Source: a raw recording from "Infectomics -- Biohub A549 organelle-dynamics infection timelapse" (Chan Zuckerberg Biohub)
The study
Live A549 human lung adenocarcinoma cells carrying a fluorescent organelle reporter are imaged over time on Mantis, a correlative label-free and light-sheet microscope, either uninfected or with Zika or dengue virus.

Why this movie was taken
It is one of many fields in a systematic collection, not chosen for what it shows, and may be uneventful. It is one of 12 dengue fields (MOI 5, wells C2 and C4); this one is from well C2. Uninfected and Zika fields were filmed for comparison. Top panel: light-sheet fluorescence, green = G3BP1, a cytosolic protein that gathers in stress granules. The archive lists a magenta viral sensor, but this well shows only background there, so no channel reports which cells are infected. Bottom panel: label-free phase of the same field, one plane. 44 frames, 27.6 min apart, from 4 h to 23.8 h after infection (taking the archive's 'hours post perturbation' as the first frame); 0.183 µm per pixel. Fluorescence is a projection that may not span the whole cell depth, at fixed contrast with gamma 0.7; the brightest parts can saturate. Bleaching, drift and focus are uncorrected.

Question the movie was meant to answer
Do G3BP1 distribution and cell appearance change over this period after dengue virus is added, and if so when and in which cells?

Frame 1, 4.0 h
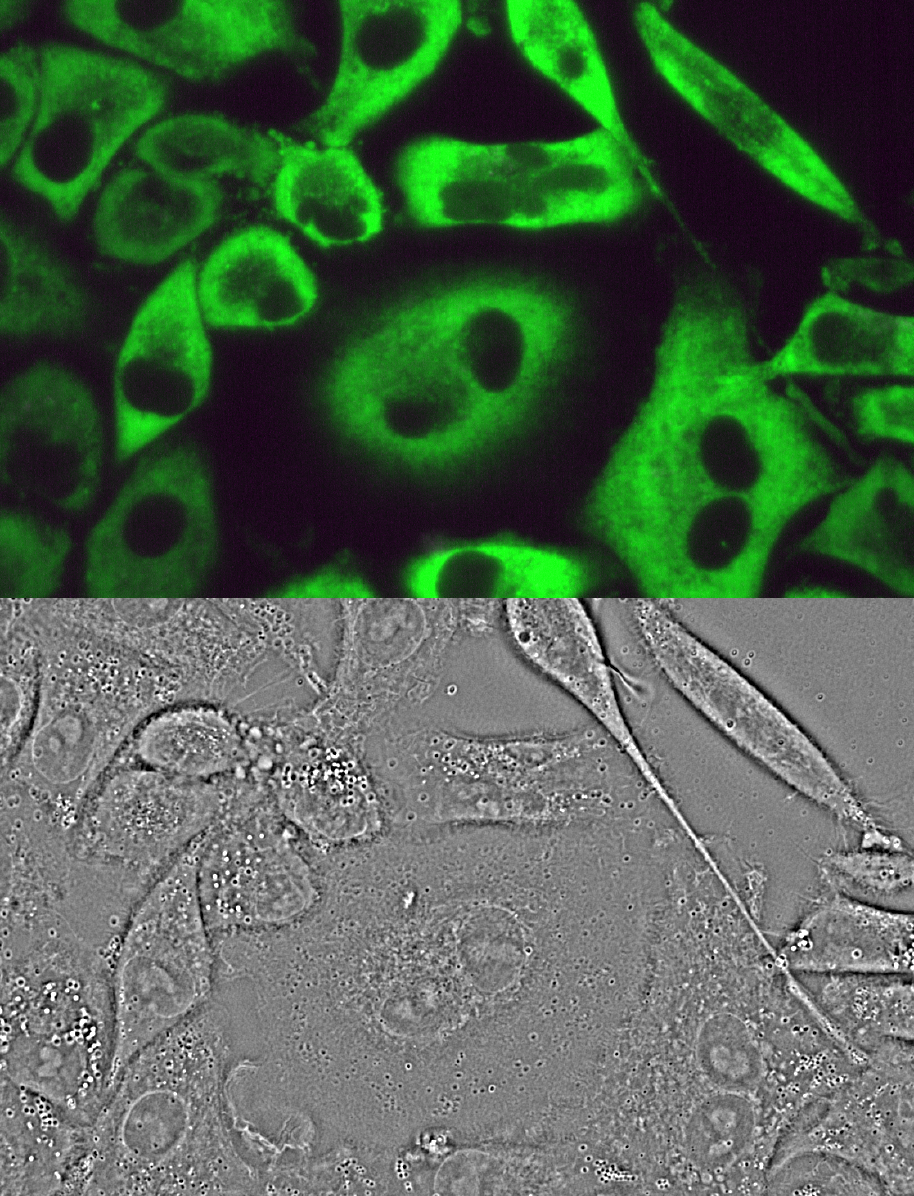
These A549 lung epithelial cells hold most of their G3BP1 dispersed through the cytosol, the resting state for this RNA-binding protein. Under stress, kinases such as PKR, which senses double-stranded RNA, phosphorylate eIF2α and stall translation. The mRNAs released from ribosomes then bind G3BP1, which cross-links them into stress granules. Dengue replicates its RNA inside ER-derived membrane compartments that partly hide it from sensors, and in other work flaviviruses often suppress granule assembly, so infection need not produce granules. The movie asks whether G3BP1 condenses or the cells deteriorate as infection proceeds.

At 4 h, virus that has entered is probably only in early translation and replication. G3BP1 fills the cytoplasm smoothly, is excluded from the nuclei, and forms no convincing stress granules, so translation is probably not broadly arrested. Cells differ in G3BP1 brightness, reflecting both reporter expression and thickness: the large binucleate cell in the centre fades outward although phase shows its thin lamella spreading well beyond. Phase also shows intact nuclei with nucleoli, and refractile droplets or vesicles, probably lipid-rich, abundant in some cells. A spindle-shaped cell extends a long, thin process over its neighbours. The cells look attached and largely healthy, and nothing yet identifies which are infected.

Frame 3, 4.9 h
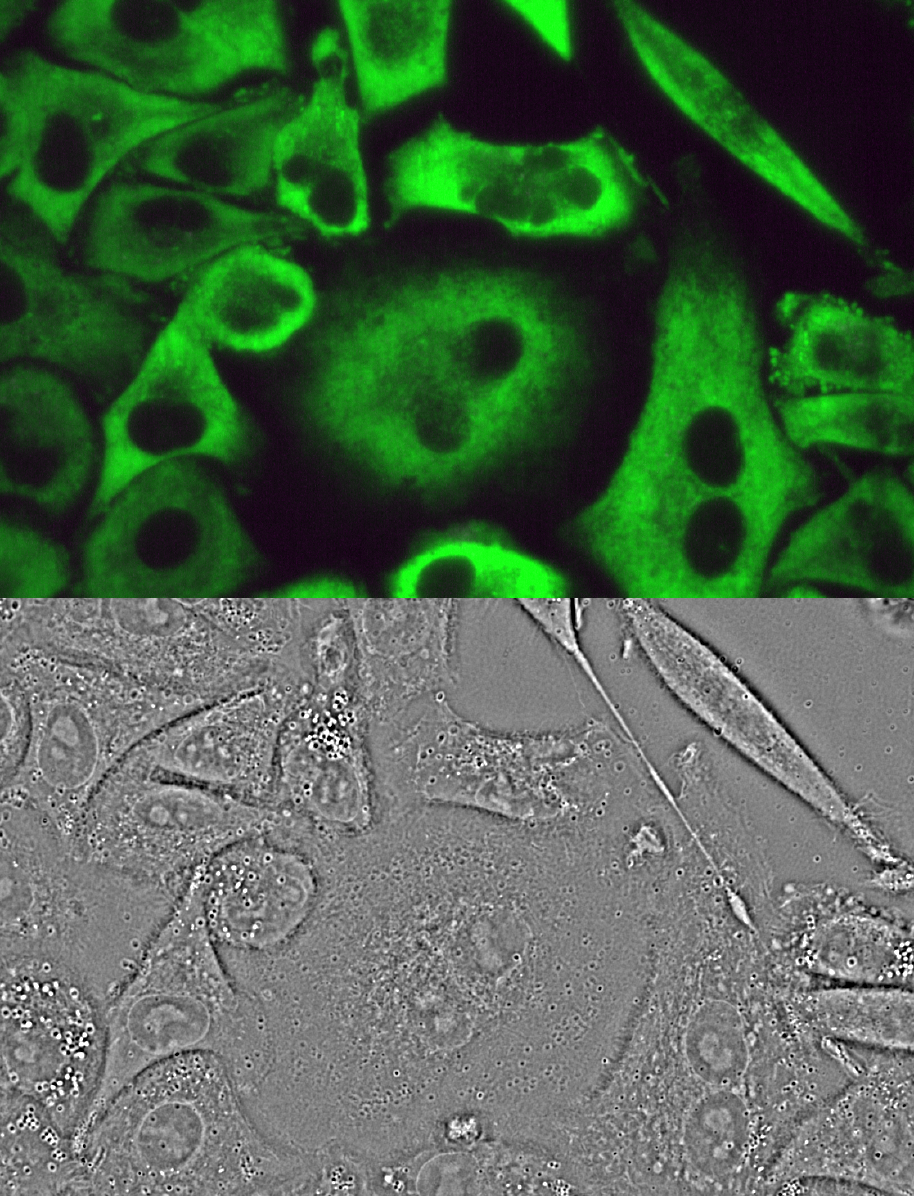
G3BP1 stays dispersed and excluded from nuclei in every cell, so the changes here are in motility and adhesion, with no sign of a stress response. The cell at the right margin pulls in its pointed edge by 4.5 h and becomes studded with G3BP1-bright knobs that persist at 4.9 h. These sit on its outline, where phase shows a rough, refractile surface, so they are probably cytosol-filled blebs or retraction remnants from actomyosin contraction rather than stress granules. This could be ordinary retraction or early injury; later frames should tell.

The spindle-shaped cell moves out of view while its long process shortens to a swollen tip, like a trailing tail detaching. The neighbouring binucleate cell extends a thin protrusion along the space beside it. At upper left, two rounded neighbours flatten and elongate; they may be recent daughters respreading, but no division was seen. Such motility is normal for subconfluent A549 cells and cannot be assigned to dengue.

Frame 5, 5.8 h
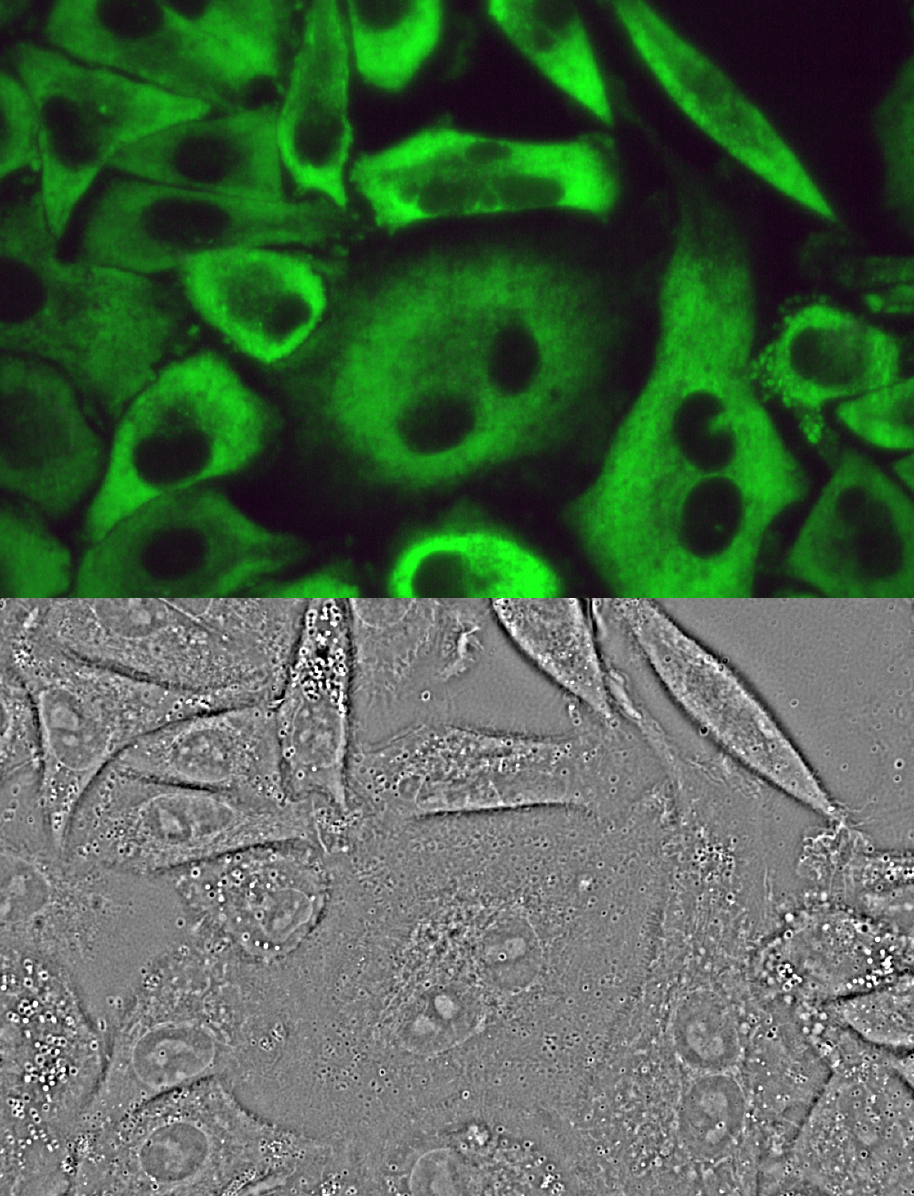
G3BP1 stays diffuse in the cytosol and largely excluded from nuclei, so 5.8 h still brings no convincing stress granules and no sign of widespread translation arrest. The cells are mainly remodelling shape and contacts. The spindle cell's process shortens sharply by 5.4 h while its body moves back into view along the same line, so my trailing-tail reading now looks doubtful; the process may instead have been a leading extension.

On the left, a cell withdraws the arm that touched its rounded neighbour, opening a gap, then broadens. In the large central cell the nuclei reposition, probably through cytoskeletal forces. In the other large binucleate cell, one nucleus acquires a G3BP1-filled notch at 5.8 h, perhaps an infolding or overlying cytoplasm.

The knobbed cell at the right margin is now fringed by G3BP1-bright beads outside its main body. That strengthens the case for blebs or retraction remnants over granules. It keeps its cytosolic G3BP1 and nuclear exclusion, so it has not lysed.

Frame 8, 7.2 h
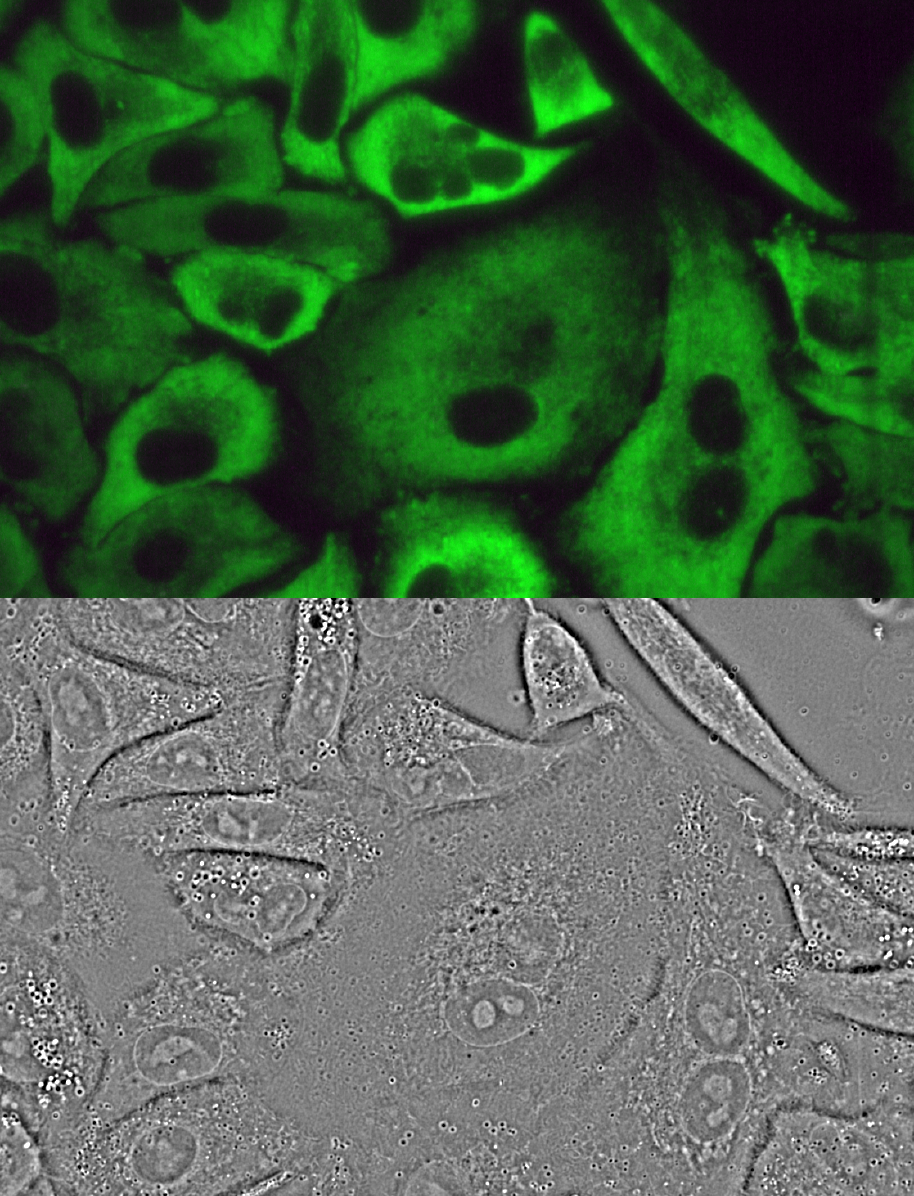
G3BP1 stays dispersed through 7.2 h, with no convincing stress granules, so these cells still show no sign of widespread translation arrest. The knobbed cell at the right margin now spreads: by 6.3 h it is angular and extending arms, and by 7.2 h most of its beads have gone, with some left at one tip. That favours reversible retraction over early death or granules.

The tapered cell at the upper edge is probably dividing. A smooth, round cell there at 6.3 h has G3BP1 throughout and no dark nucleus, as expected after nuclear-envelope breakdown. A smaller cell follows at 6.8 h and flattens by 7.2 h, but I see no sister, so simple rounding remains possible.

The bright cell above the central one draws in one end to a point, exposing several G3BP1-free compartments, probably nuclear lobes or multiple nuclei, though vacuoles are possible. The notch in the binucleate cell's nucleus is gone by 6.3 h, so it was transient. One nucleus of the large central cell loses contrast in G3BP1 yet stays intact in phase, suggesting overlying cytoplasm rather than leakage.

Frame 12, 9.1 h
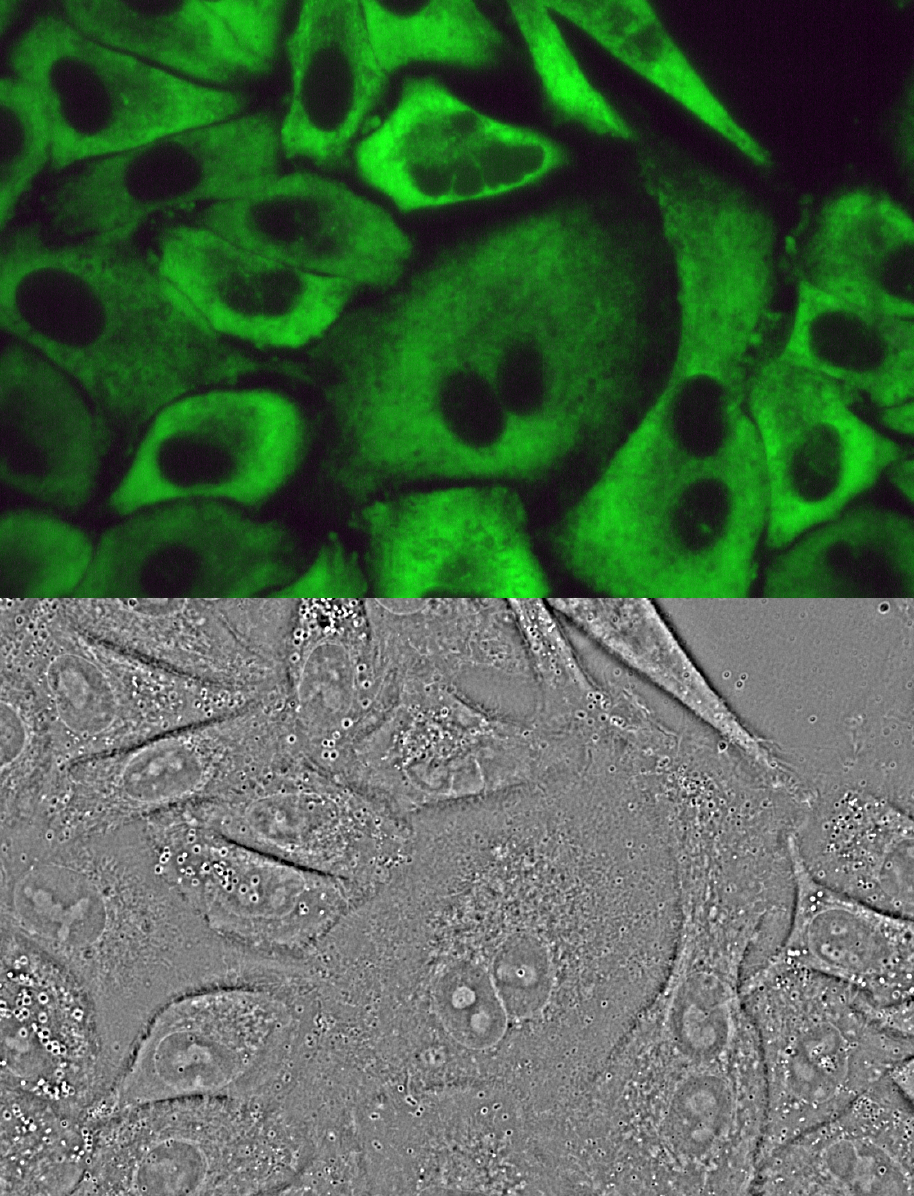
G3BP1 remains dispersed through 9.1 h without convincing stress granules, so any dengue replication has not triggered visible granule assembly here. The clearest change is crowding: a cell near the right margin pushes toward the large binucleate cell and lies along its flank by 8.6 h, closing much of the gap. A deep G3BP1-filled notch crosses the binucleate cell's upper nucleus at 8.1 h beside the approaching edge, shrinks by 8.6 h and is almost gone by 9.1 h. Its timing suggests transient nuclear indentation or overlying cytoplasm, perhaps from contact, rather than envelope rupture.

In the large central cell, the faint nucleus regains strong G3BP1 exclusion as it settles against its partner, supporting overlying cytoplasm over leakage. The bright cell's G3BP1-poor compartments pack together, separated by thin cytoplasmic septa; nuclear lobes or vacuoles both remain possible. The tapered upper cell elongates, showing active spreading but not proving division. A few beads persist beside the once-knobbed cell's edge, probably retraction remnants.

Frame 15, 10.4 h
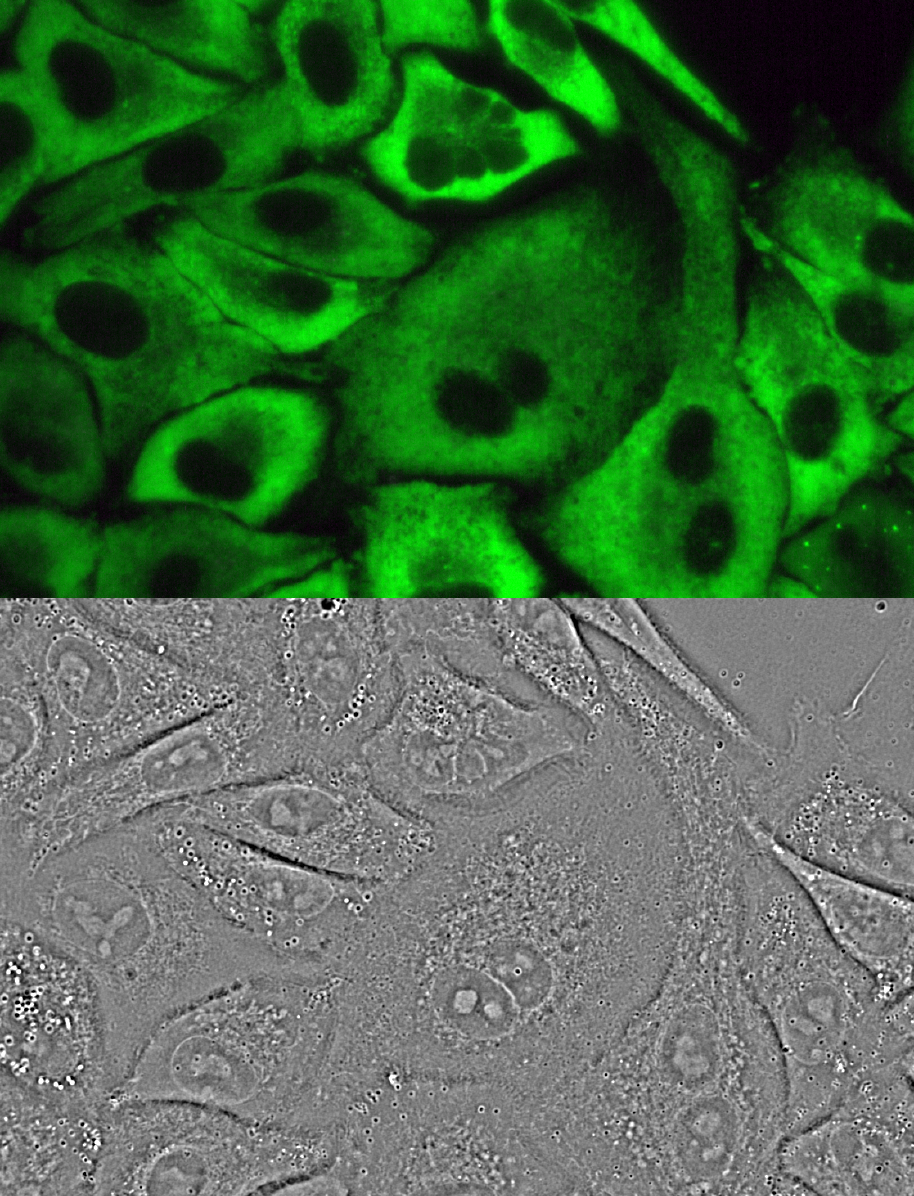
The dim cell at the lower right margin now gathers part of its G3BP1 into several small, discrete bright foci around the nucleus, the first convincing stress-granule candidates in this field. They are absent at 10.0 h and present at 10.4 h, which fits the rapid condensation expected when stalled translation releases mRNA onto G3BP1. They lie inside an attached cell with an intact nucleus, unlike the surface beads seen earlier. Dengue RNA activating PKR is a plausible trigger, but infection is unmarked and other stresses could do the same; later frames must show whether they persist. A few fainter specks appear in a cell above it at the same margin, while most cells stay diffuse.

The binucleate cell narrows its upper arm, mostly by 9.5 h, and briefly exposes bleb-like or ring-like remnants beside it. Neighbouring cells then spread into that space. The bright cell's G3BP1-poor lobes regroup into a rosette, so they are mobile, but their identity remains unresolved.

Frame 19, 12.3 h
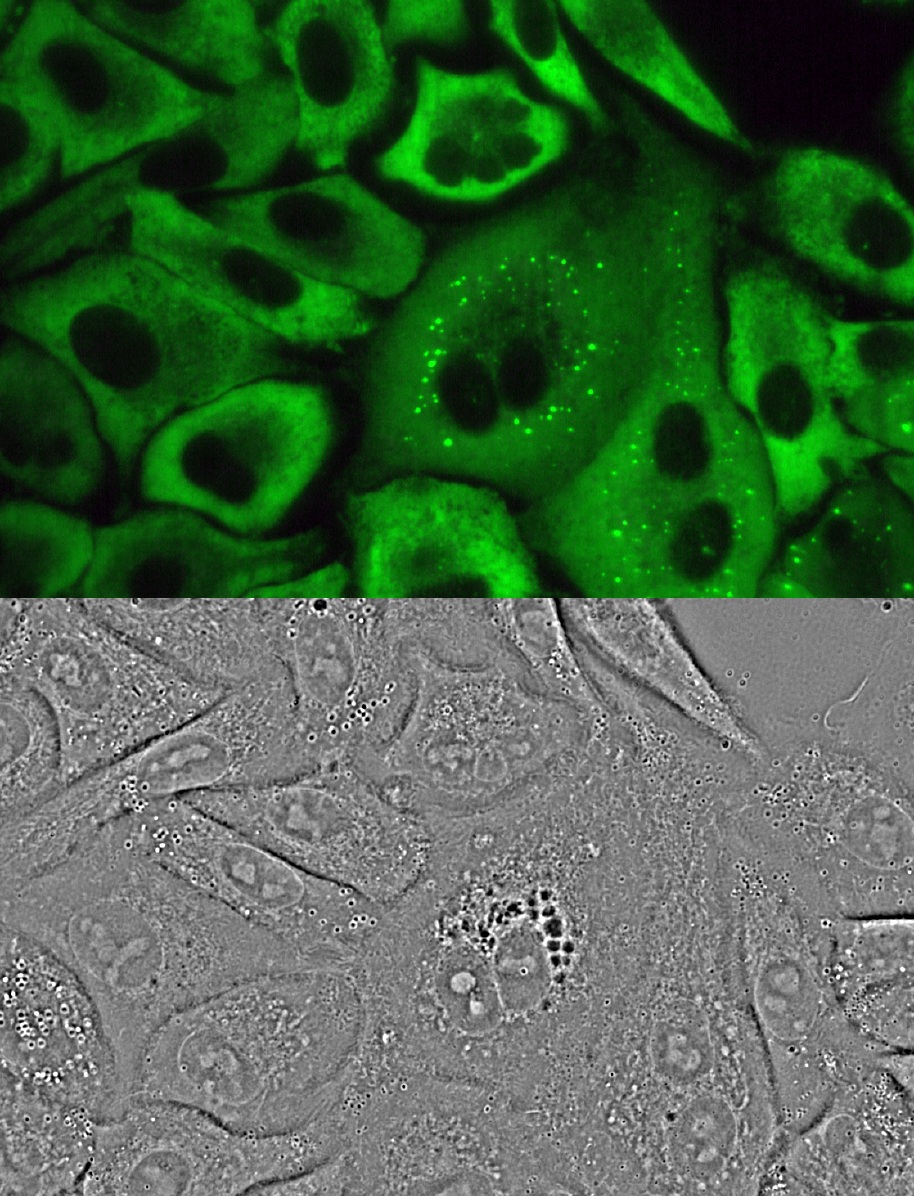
Stress granules now assemble in two more cells in sequence, so translation has probably stalled in each. The large binucleate cell goes from diffuse G3BP1 to dozens of small granules within one interval, by 10.9 h, and the central cell follows by 11.4 h. The lower-right cell keeps its foci, which supports reading them as real granules, and a cell that moves in from the right margin just above it already carries some at 11.8 h. In the binucleate cell, the granules become fewer by 12.3 h, through fusion, partial dissolution or both. Those in the central cell draw inward into a ring around its nuclei, possibly by transport along microtubules.

That cell also develops dark, rounded bodies beside its nuclei, obvious in phase from 11.8 h, the largest about 3 µm across by 12.3 h. They lie where G3BP1 is depleted, inside the granule ring, and are probably fluid-filled vacuoles from swollen ER or endosomes. Their appearance after the granules suggests progressing stress, though both nuclei stay intact. Most neighbours remain diffuse, so a cell-by-cell trigger such as dengue RNA activating PKR is plausible, but infection is unmarked.

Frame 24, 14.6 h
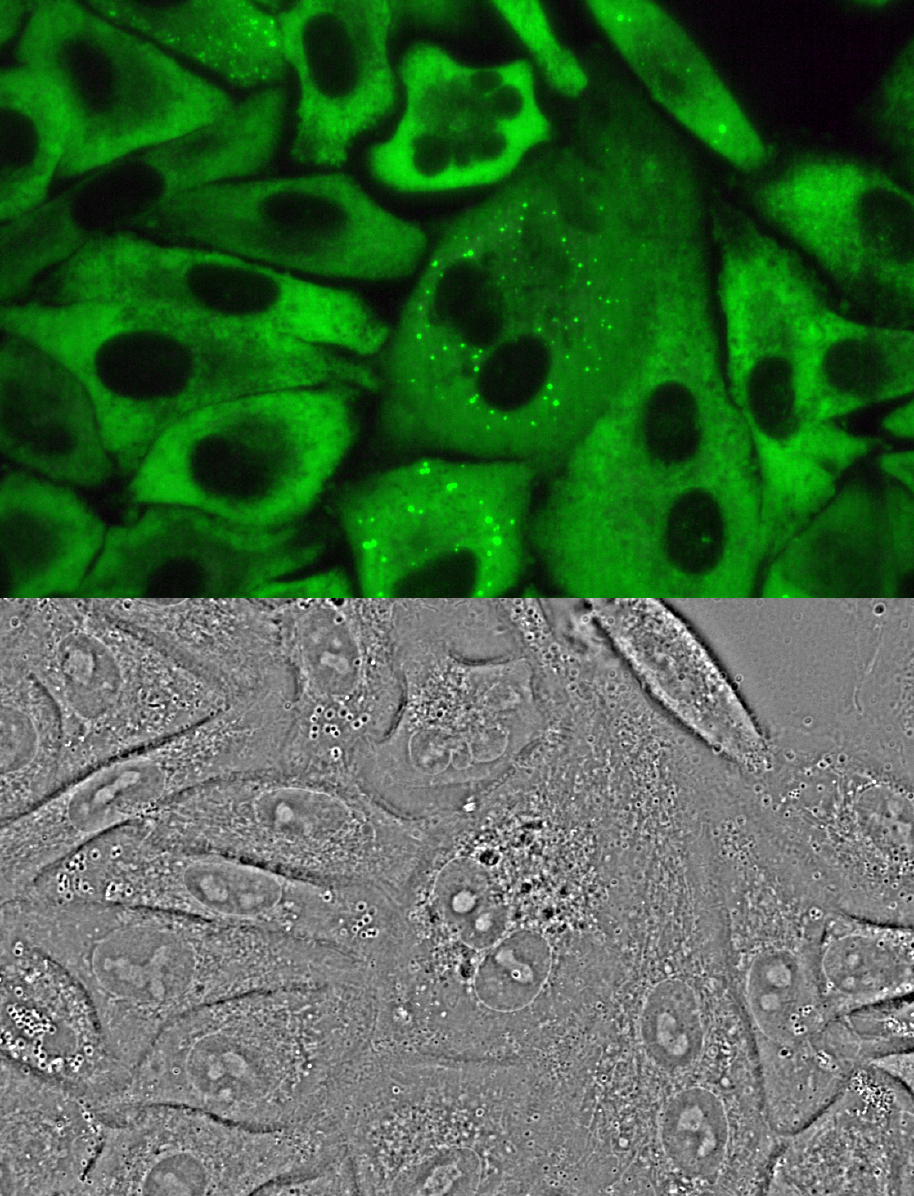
Stress granules now turn over cell by cell: some cells dissolve them as others assemble them, so the translation arrest they imply is probably transient. The large binucleate cell loses its granules gradually and has diffuse G3BP1 again by about 14 h, roughly three hours after they formed; the lower-right cell clears its foci by 14.6 h. Both remain attached. The cell below the central one assembles many granules abruptly at 14.1 h, then has fewer by 14.6 h. A cell at the upper left forms fine ones at 14.6 h. A second spindle cell at the upper edge, which unlike the first never bore the long process, shows a few foci from 13.2 h, and a cell at the right margin becomes speckled over the same period.

In hepatitis C infection, repeated granule assembly and disassembly is linked to GADD34, a phosphatase cofactor that reverses eIF2α phosphorylation (PMC4996823); dengue could do likewise here, but infection is unmarked. The central cell keeps its granules while its nuclei swivel around each other. Its vacuoles shrink and scatter, though a few near 2 µm persist, so its injury has eased only in part.

